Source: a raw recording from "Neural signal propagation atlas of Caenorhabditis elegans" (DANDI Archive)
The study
The authors stimulate single head neurons one at a time with a cell-sized two-photon spot, usually about every 30 s, while imaging calcium across the head, to measure how activity passes between neurons and compare this with the anatomical wiring.

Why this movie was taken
It is a short excerpt from one of many such recordings, not chosen for what it shows. The animal is an immobilized but awake L4 larva (worm 106, wild-type background, strain AML462) with nuclear GCaMP6s (brighter with more calcium) and the light-activated actuator GUR-3/PRDX-2 in its neurons. Left: fluorescence; small spots are neuronal nuclei. Right: change relative to the first 7 s, orange up, blue down, saturating at ±83%, each frame averaged with the one before. A ring marks the laser's aim from 3 s before each pulse and turns red during it: URXR at 7.6-8.1 s, an unidentified neuron at 50.5-51.0 s. There are 119 frames at 2 volumes/s, 0 to 58.99 s; each is a maximum projection of about 25 planes, so depth is lost. Motion and bleaching are not corrected: movement gives paired orange and blue edges, and a flash only during a pulse may be laser artefact. Scale not recorded; the view may be rotated or mirrored.

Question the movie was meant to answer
Does calcium change in the targeted neuron or in other neurons around each pulse, and if so where, when and in which direction?

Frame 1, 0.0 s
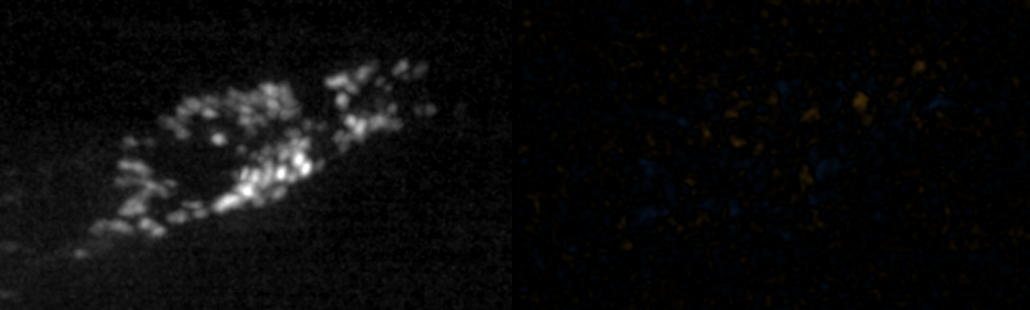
The head ganglia of an awake, immobilized L4 worm hold most of its neurons, packed around the pharynx and sending their processes into the nerve ring, where they meet at chemical synapses and gap junctions and also release neuropeptides. Because GCaMP6s sits in the nuclei, each spot is one cell's nucleus and its processes are unseen; the nucleus-poor gap between the small cluster and the larger groups is probably the nerve ring, and the dark oval among the larger groups probably the pharynx. Brightness differs between nuclei through expression, resting calcium and overlap in projection, so the brightest cells need not be the most active.

The experiment will drive URXR first. In other work URX is a tonically active oxygen sensor that influences arousal and locomotion. Light acting through GUR-3/PRDX-2 should depolarize it and raise its calcium, and neurons it excites or inhibits could then rise or fall, the nuclear signal following over seconds.

No pulse has been given yet, and the network is near its resting reference. Weak, scattered increases and decreases, without a coordinated pattern across a ganglion, fit noise plus perhaps small spontaneous fluctuations. The slightly stronger patch near the gap could be one cell's ongoing activity, but one frame cannot show that.

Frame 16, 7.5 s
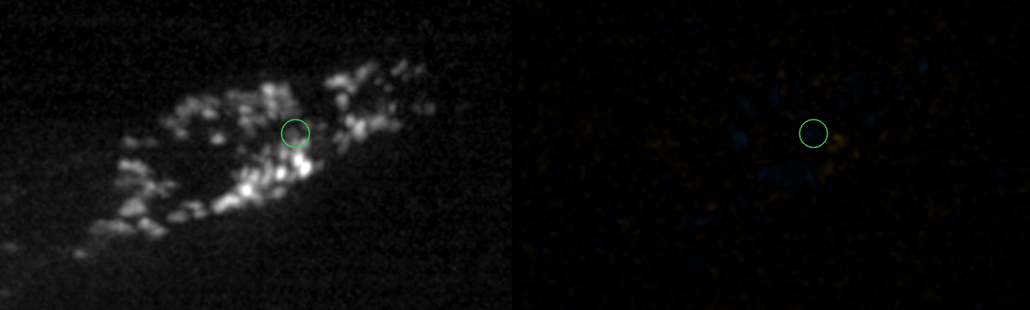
The head network stays near its resting calcium level up to the pulse, and URXR, now targeted but not yet driven, shows no clear rise. Its dim nucleus lies at the edge of the nerve-ring gap, between the two larger groups. The faint decrease at the target and faint increase just beside it are no larger than the earlier flicker, and neighbouring opposite changes like these could come from slight movement.

The small group at the far end of the larger ganglia brightened weakly as a block near 4 s and was below reference by 5 s. Nuclear GCaMP6s usually decays over seconds, so such a shared reversal is more likely a small shift in position or focus than coordinated firing. The patch near the gap in the first frame did not persist, which weakens the idea of sustained activity there.

This quiet baseline means that a larger, lasting change after the pulse would stand out, although spontaneous activity could still coincide with it.

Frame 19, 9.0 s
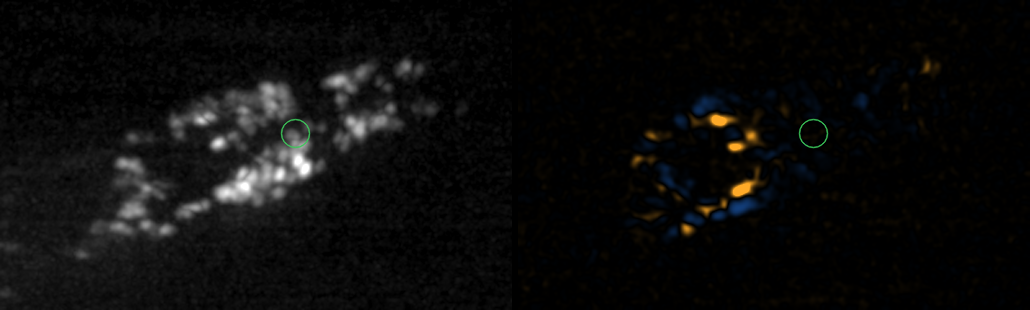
A few neurons switch on as the tissue around the pharynx moves abruptly, about 1 s after the URXR pulse, while URXR itself has not yet responded. Its nucleus stays within its earlier flicker, so activation may be slow, weak or absent.

The flanks are still in place at 8.5 s. By 9.0 s, nuclei along both sides of the dark oval show strong increases on their pharynx-facing side, with decreases outside. Both flanks have been drawn inward, probably by a pharyngeal or head-muscle contraction; calcium spreading from URXR would not give this mirrored pattern, and URXR's immediate neighbours barely change.

Some rises are not explained by this shift. The isolated nucleus beside the oval is nearly twice as bright in its displaced position. A dim nucleus next to it already rises slightly at 8.5 s, one volume before the movement is visible. At the tip of the small cluster, which has not moved, one nucleus is about 80% brighter. Calcium therefore probably rises in these cells, with or just before the movement, and they may help to produce it. One event after a pulse cannot show that URXR caused either.

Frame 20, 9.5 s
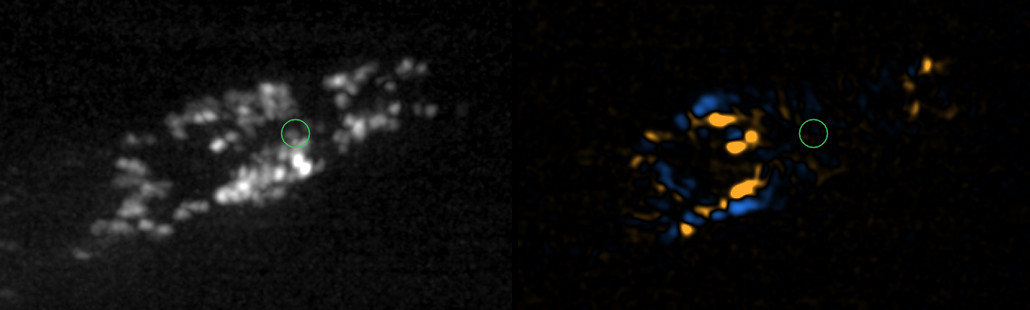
The tissue around the pharynx is still drawn inward, but it is not settling into a new posture: the dimmer flank has already come back by about a third, while the brighter flank has hardly returned. The contraction has therefore lasted longer than one volume. The increases and decreases along the flanks look stronger mainly because each change frame is averaged with the one before, so a shift present in both volumes shows at full strength.

The isolated nucleus beside the oval remains nearly twice its earlier brightness although displaced, and its decrease along one side only marks the place it left. Its dim close neighbour keeps brightening. A moved nucleus would change place, not double, so calcium is the better reading for this pair.

Across the nerve-ring gap, nuclei at the tip of the small cluster have roughly doubled while the cluster stays in place and its larger nuclei stay constant. These neurons are probably activating together with the movement. URXR still shows no clear rise about 2 s after its pulse began, so nothing traces these signals to it.

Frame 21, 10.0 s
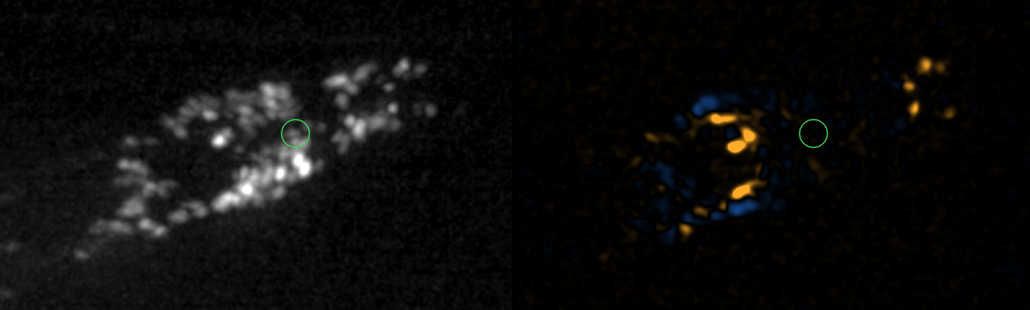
The tissue around the pharynx has almost returned, while a few neurons hold raised calcium. The paired increases and decreases along both flanks weaken but keep their positions, partly because this change frame still includes half of 9.5 s; in fluorescence, only the flanks' inner margin remains slightly displaced. The contraction thus lasted about 1 to 1.5 s, longer than the roughly 0.2 s of a normal pharyngeal pump [PMC4791602]. It could be a prolonged pharyngeal contraction, several pumps or a head-muscle twitch.

Back in its usual place, the isolated nucleus beside the oval is more than twice its earlier brightness and higher than at 9.5 s. Its close neighbour, scarcely visible at rest, is also still rising. Their growth during the return supports calcium.

At the far tip of the small cluster, several separate nuclei strengthen without matching decreases or any shift of the cluster, so these neurons are probably activating together, perhaps linked to the movement. URXR shows no clear rise about 2.4 s after its pulse began, so these changes cannot be traced to it.

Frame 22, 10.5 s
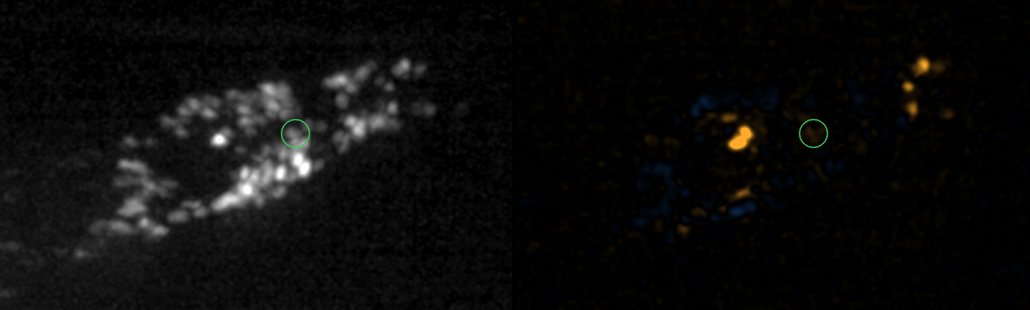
URXR now shows its first rise above its earlier flicker, about a third brighter some 3 s after its pulse began. It is a single volume of a dim nucleus, so only persistence would make it a response. In other worms of this dataset, stimulated AIYR and AWAL nuclei also began to climb 2 to 3 s after the pulse, so this delay suits a slow actuator and nuclear signal.

The calcium rise in the isolated nucleus beside the oval is better supported, because it outlasts the movement: the flanks are back in place, their remaining paired changes are about what averaging would leave, and this nucleus is more than twice its earlier brightness. Its close neighbour also stays strongly raised and now merges with it. From their apparent position they might be pharyngeal neurons active with the contraction, but that is a guess: depth is lost and they are unidentified.

In the small cluster, three nuclei at the far tip stay raised. The outermost dips in this volume, no more than its usual flicker. All these rises began before URXR's, so a link to it remains unproven.

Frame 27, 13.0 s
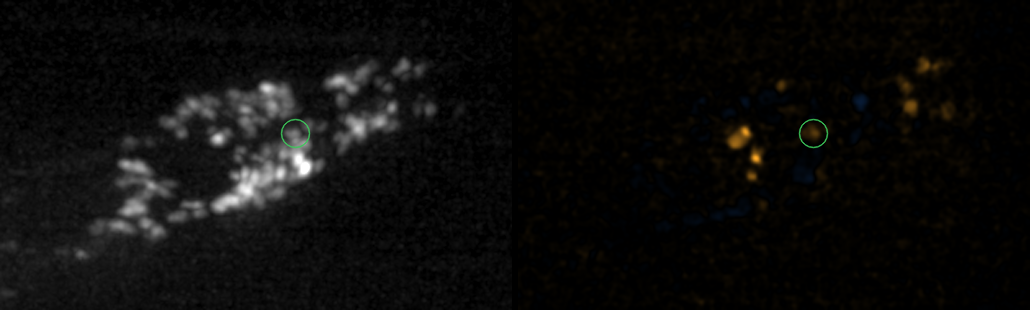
URXR has stayed raised since about 10.5 s and is still building, from roughly 20% at first to about a third above baseline, some 5 s after its pulse began. The nucleus has not shifted, and the build-up over seconds resembles that of other stimulated neurons in this dataset, so a slow response is likely. Spontaneous activity is not excluded, because other cells rose earlier.

Elsewhere activity is shifting between cells. The movement edges along the flanks have mostly gone since about 11.0 s, yet the pair beside the oval outlasts them: the isolated nucleus fades first, its neighbour about a second later. This gradual, unequal decline fits calcium clearing from two separate neurons. From about 11.5 s, two further nuclei next to them rise step by step, without the contraction's paired edges, so they are probably being recruited late, though whether by the first pair is a guess.

Nuclei at the small cluster's tip stay raised, including an outer one. Two weak, lasting decreases, one across the gap and one near URXR, may be falling calcium or residual displacement.

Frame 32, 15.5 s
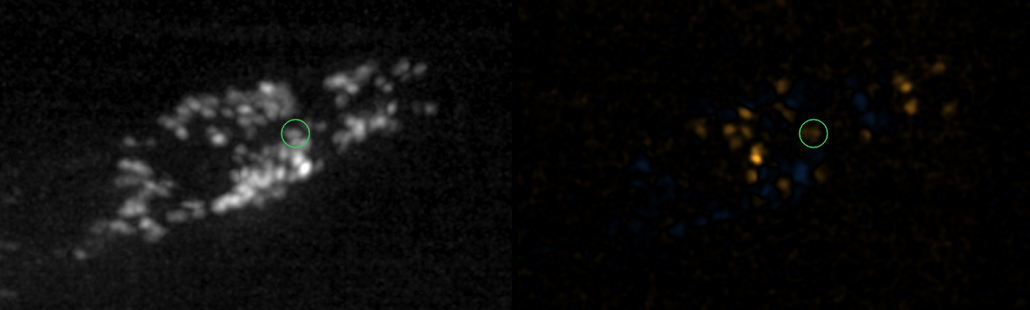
URXR holds its raised calcium, averaging a little over 40% above baseline from 13 to 15.5 s. Its volume-to-volume flicker is mostly like that before the pulse, and its nucleus stays in place, so the apparent peaks and dips add little. A sustained plateau 5 to 8 s after the pulse favours a slow response, although other cells are active too.

The late-recruited neuron beside the first pair stays strongly raised throughout, more than twice its resting brightness. Its adjoining partner weakens and partly returns, so recruitment of that second cell is less certain.

The isolated nucleus brightens again at 14.0-14.5 s, then drops close to its reference level by 15.5 s, and the tip nucleus that rose with it at 9.0 s does much the same. The rebound could be a second burst shared by both, but such a quick fall is fast for nuclear GCaMP6s, so uneven depth sampling may contribute.

A different set is starting: a nucleus in the brighter flank and the small cluster's gap-facing nucleus climb slowly from about 14 s. Other tip nuclei remain raised.

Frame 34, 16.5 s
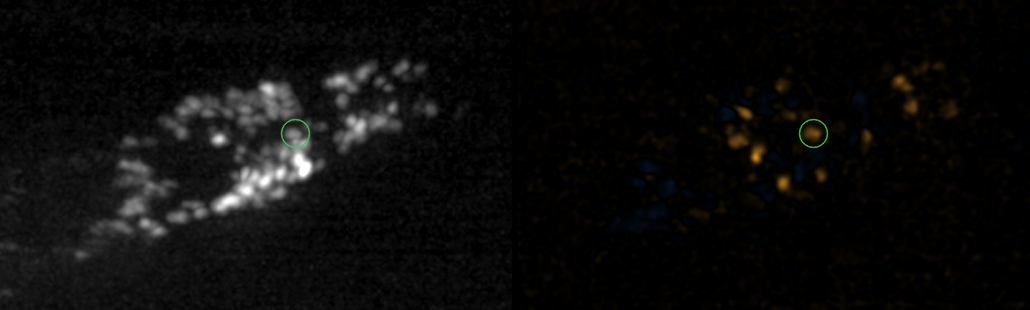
URXR reaches its highest level so far, averaging about 60% above baseline at 16-16.5 s, about 9 s after its pulse began. A nucleus close by falls away at 16.0 s and returns at 16.5 s while URXR stays high and in place, so slight movement does not explain it. A slow response is the likeliest reading, but the other cells' earlier rises still cannot be traced to it.

Neurons in three places are now climbing together: one in the brighter flank, one in the dimmer flank next to the oval, and the gap-facing nucleus of the small cluster. They are far apart and neighbouring nuclei have not shifted, so a shared network input is more likely than displacement. Over the same seconds a nucleus beside the dimmer-flank riser is beginning to dim.

The late-recruited neuron stays raised but weaker, and its partner has faded, so that second recruitment remains doubtful. The isolated nucleus brightens again, another reversal quick enough that depth sampling probably contributes. The small cluster's tip stays moderately raised.

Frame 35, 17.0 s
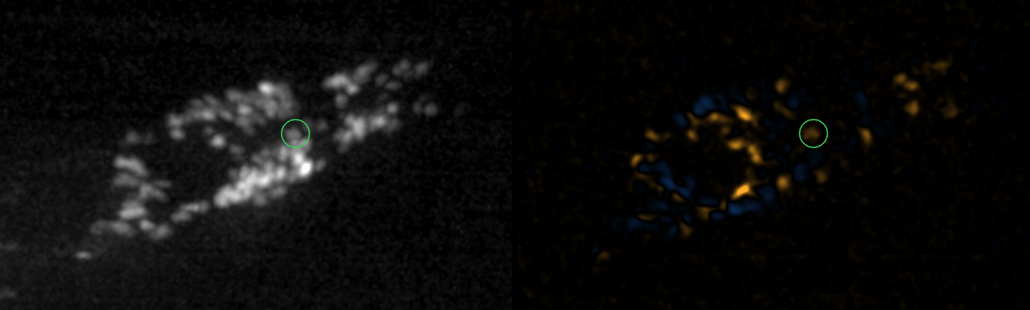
The tissue around the pharynx has moved abruptly again, about 9 s after the URXR pulse and with no new stimulus. Increases line the pharynx-facing side of both flanks, with decreases outside them, much as at 9.0 s. The nuclei also look smeared in fluorescence, as if they moved while the volume was being scanned. This recurrence suggests an intermittent movement the worm makes on its own, probably a pharyngeal or head-muscle contraction, and weakens the idea that the URXR pulse caused the first one.

The new strong increases along the flanks therefore say little about calcium. The isolated nucleus shifts and dims in fluorescence, so its remaining increase, partly carried over by averaging, does not show a fresh burst.

URXR, away from the largest displacement, stays raised but weaker, so its stepwise climb has stopped for now; movement could contribute to the drop. The small cluster's tip remains moderately raised, with no clear spread.

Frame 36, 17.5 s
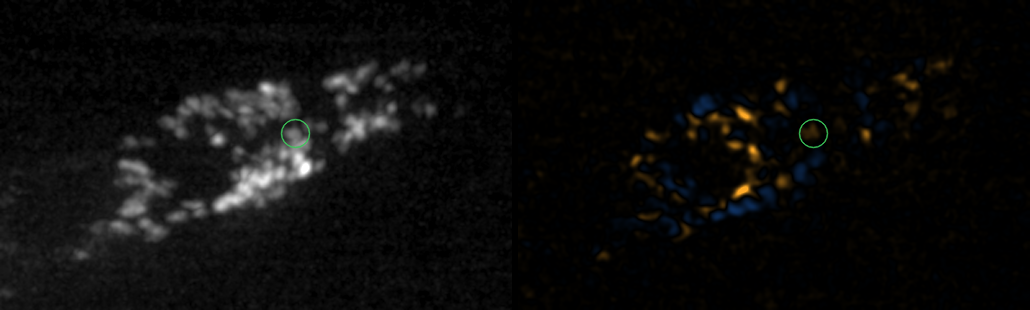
The second movement is already over: in fluorescence both flanks are back at their resting positions and nuclei are sharp again. The strong paired changes along the flanks, including the broad outer decrease, are carried over from 17.0 s by averaging, so they show neither continuing displacement nor firing. The contraction therefore fits within about one volume, half a second or less, as a single pharyngeal pump of about 0.2 s would [PMC4791602], although head muscle is not excluded. It was clearly shorter than the first, which lasted 1 s or more.

The isolated nucleus is compact and brighter again, which suggests that its dimming at 17.0 s came from motion, not falling calcium, but does not establish a new burst.

URXR remains raised by about a third, about 10 s after its pulse began, lower than at 16.5 s but well above its level before the pulse. The contraction passed without ending this plateau, which supports calcium over displacement. The small cluster's tip stays modestly raised.

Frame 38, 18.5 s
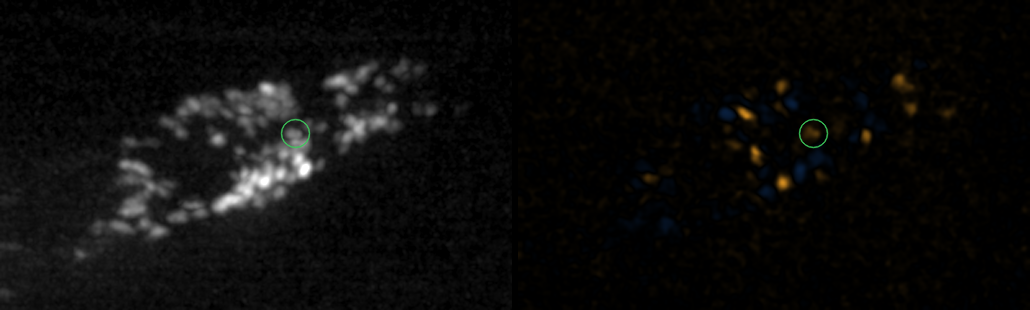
With the second movement over, a distributed set of neurons is left with raised calcium, and one neuron is losing it. The paired changes along both flanks nearly vanish by 18.0 s, as expected once the displaced 17.0 s volume drops out of the average.

In the brighter flank, the compact nucleus that began climbing near 14 s is now about 75% brighter and kept growing through the contraction, which supports calcium. The nucleus in the dimmer flank next to the oval has more than doubled. The decrease beside it is centred on a separate nucleus, about a third dimmer, in its own position, while other nuclei of the flank have not moved. A shift would not dim one cell and brighten another that far away, so these two neurons are probably changing in opposite directions. The late-recruited nucleus beside the oval stays raised and the isolated nucleus is fading.

URXR stays about 40% above baseline, some 11 s after its pulse began, so a slow response is likely though unproven from one pulse. One nucleus near the small cluster's tip strengthens as the outermost fades, again suggesting separate activity.

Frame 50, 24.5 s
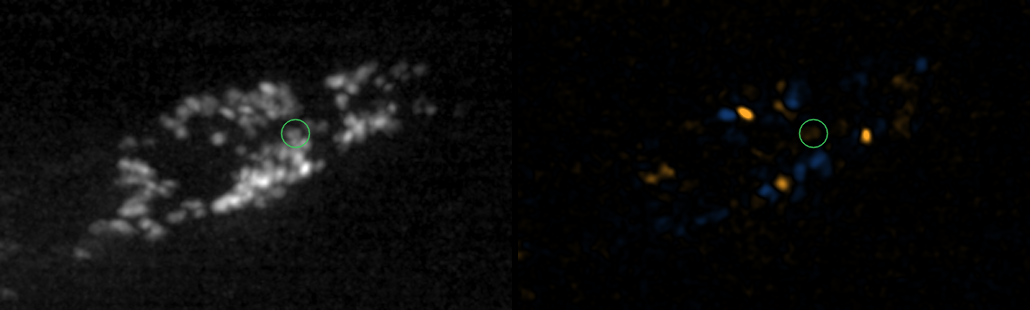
The head network holds two opposite groups of neurons. The compact nucleus in the brighter flank, the dimmer-flank nucleus beside the oval and the small cluster's gap-facing nucleus have climbed together since about 14 s and now sit at a plateau, roughly 80%, 200% and 120% above their starting levels. Over the same seconds the nucleus next to the dimmer-flank riser has lost more than half of its signal, and a bright nucleus near URXR and two in the brighter flank have dimmed by about 20 to 30%. Nearby nuclei keep their positions to within a small fraction of a nucleus, so this is better explained by calcium rising in some cells and falling in others than by displacement. In other recordings, the command neuron AVA and motor neuron RME show long, opposed activity like this [PMC13661047]; these cells are unidentified, so the match is only in pattern.

URXR averages nearly 40% above baseline from 19 to 24.5 s, with the flicker it had before the pulse, so its apparent comings and goings are noise on a sustained rise. Whether URXR drives the two groups is unknown.

The late-recruited nucleus beside the oval and the small cluster's tip are fading.

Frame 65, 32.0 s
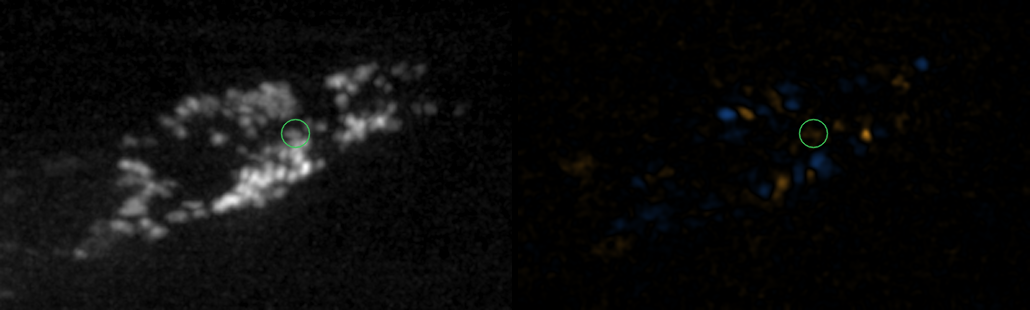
The tissue around the pharynx twitches a third time, at 25.0 s: a pharynx-facing streak appears in the brighter flank at the very place that brightened at 9.0 and 17.0 s, and is gone as soon as averaging allows. It lasts one volume and is much weaker elsewhere. The three twitches are about 8 s apart, which suggests a slow, spontaneous rhythm and further weakens the URXR pulse as the cause of the first.

The neurons raised together since about 14 s are now losing calcium. The brighter flank's compact nucleus and the dimmer flank's nucleus decline from about 28 s, the small cluster's gap-facing nucleus from about 30 s. Staggered declines over seconds fit calcium being cleared from separate cells better than bleaching, which is slight across the head. The nucleus that dimmed beside the dimmer-flank riser stays low, near a third of its starting level, while its neighbour is already falling. A single displaced nucleus would lose both changes together, so this is probably a separate cell with lowered calcium.

URXR stays about 30% raised through most of this period and is weakening by 32 s. Hazy increases around the far-end group, beyond distinct nuclei, probably reflect tissue drifting there.

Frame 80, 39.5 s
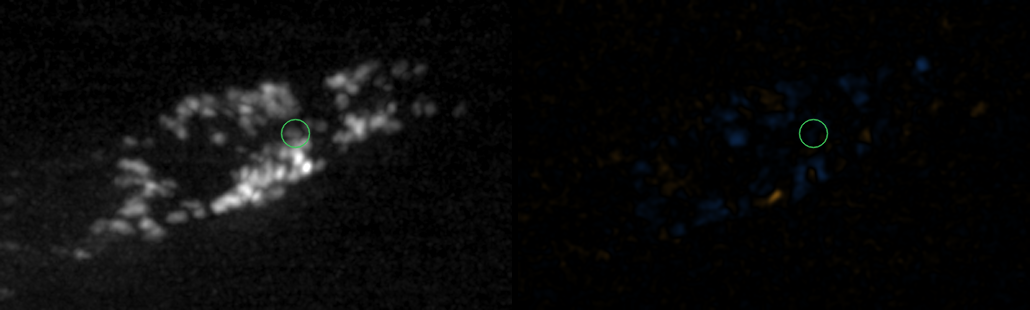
The head network is settling back toward rest, in both directions: raised neurons lose calcium and the lowered ones recover. URXR falls from about 30% before 32 s to its starting level by about 36 s, a slow return like the slow rise, so its raised state lasted about 25 s after the pulse.

The small cluster's gap-facing nucleus, still two thirds above baseline at 33 s, declines to a weak trace, as expected if its calcium is slowly being cleared. The dimmer flank's riser is nearly back by 38 s, while its lowered neighbour has recovered most but not all of its signal. The recovery argues against bleaching as the cause of that decrease, and the different timing against one displaced nucleus. In the brighter flank, the compact nucleus's increase gives way by 36.0 s to a thin streak nearer the flank's outer edge, probably drift rather than a newly active cell.

No further abrupt movement appears. Weak decreases cover several nuclei, and the isolated nucleus beside the oval lies about a quarter below its level in the first seconds. Brightness summed over the head is only about 5% lower, so bleaching alone would not account for that.

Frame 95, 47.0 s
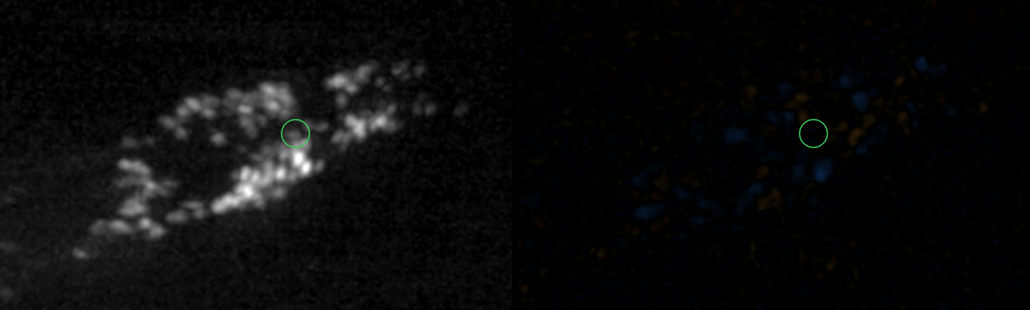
The head network is quiet in the last seconds before the second pulse, with no abrupt movement and one new local rise. URXR remains near reference about 39 s after its pulse began, so its slow increase has ended.

The isolated nucleus beside the oval holds a weak, compact decrease in every sampled frame, without a matching increase alongside. Summed head brightness has changed by only a few per cent, so bleaching is a poor explanation. Calcium below its starting level is plausible, but this nucleus was already dimming in the seconds before the first pulse, so its starting level may have been high rather than its present one unusually low. The far-end group's decreases, strongest around 41-46 s, vary in shape and have small increases beside them, so drift probably contributes there.

In the brighter flank, the residual increase turns compact at 41.0 s, then fades to a faint patch. In the small cluster, a nucleus beside the gap-facing one that had been raised brightens from about 45 s, by nearly half. The earlier cell is now at rest, so this is a neighbour becoming active. The nucleus that had been lowered in the dimmer flank has recovered.

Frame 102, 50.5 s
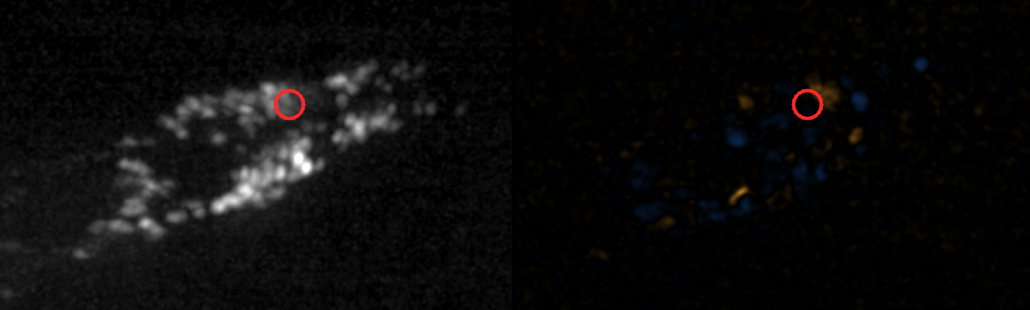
The unidentified neuron at the gap-facing end of the dimmer flank is now being driven, but its nucleus shows no clear calcium rise yet. The only increase appearing with the pulse is a hazy patch just outside the target, toward the gap. It is broader and more ragged than a nucleus and arises within about half a second, quick for nuclear GCaMP6s; other targets in this dataset also flash during their pulse and lose it within a second, so stray laser light is the likelier cause. An increase that outlasts the pulse in a distinct nucleus would favour calcium.

Other increases began before the pulse and cannot be responses to it. One nucleus in the dimmer flank has been rising since about 47 s. The small cluster's nucleus beside the earlier gap-facing one stays raised.

The tissue around the pharynx also twitches faintly at 50.0 s, just before the pulse: a crescent with an adjoining decrease appears in the brighter flank, at the place that moved at 9.0, 17.0 and 25.0 s, and lasts a single volume. The movement thus recurs without stimulation. The isolated nucleus stays below reference.

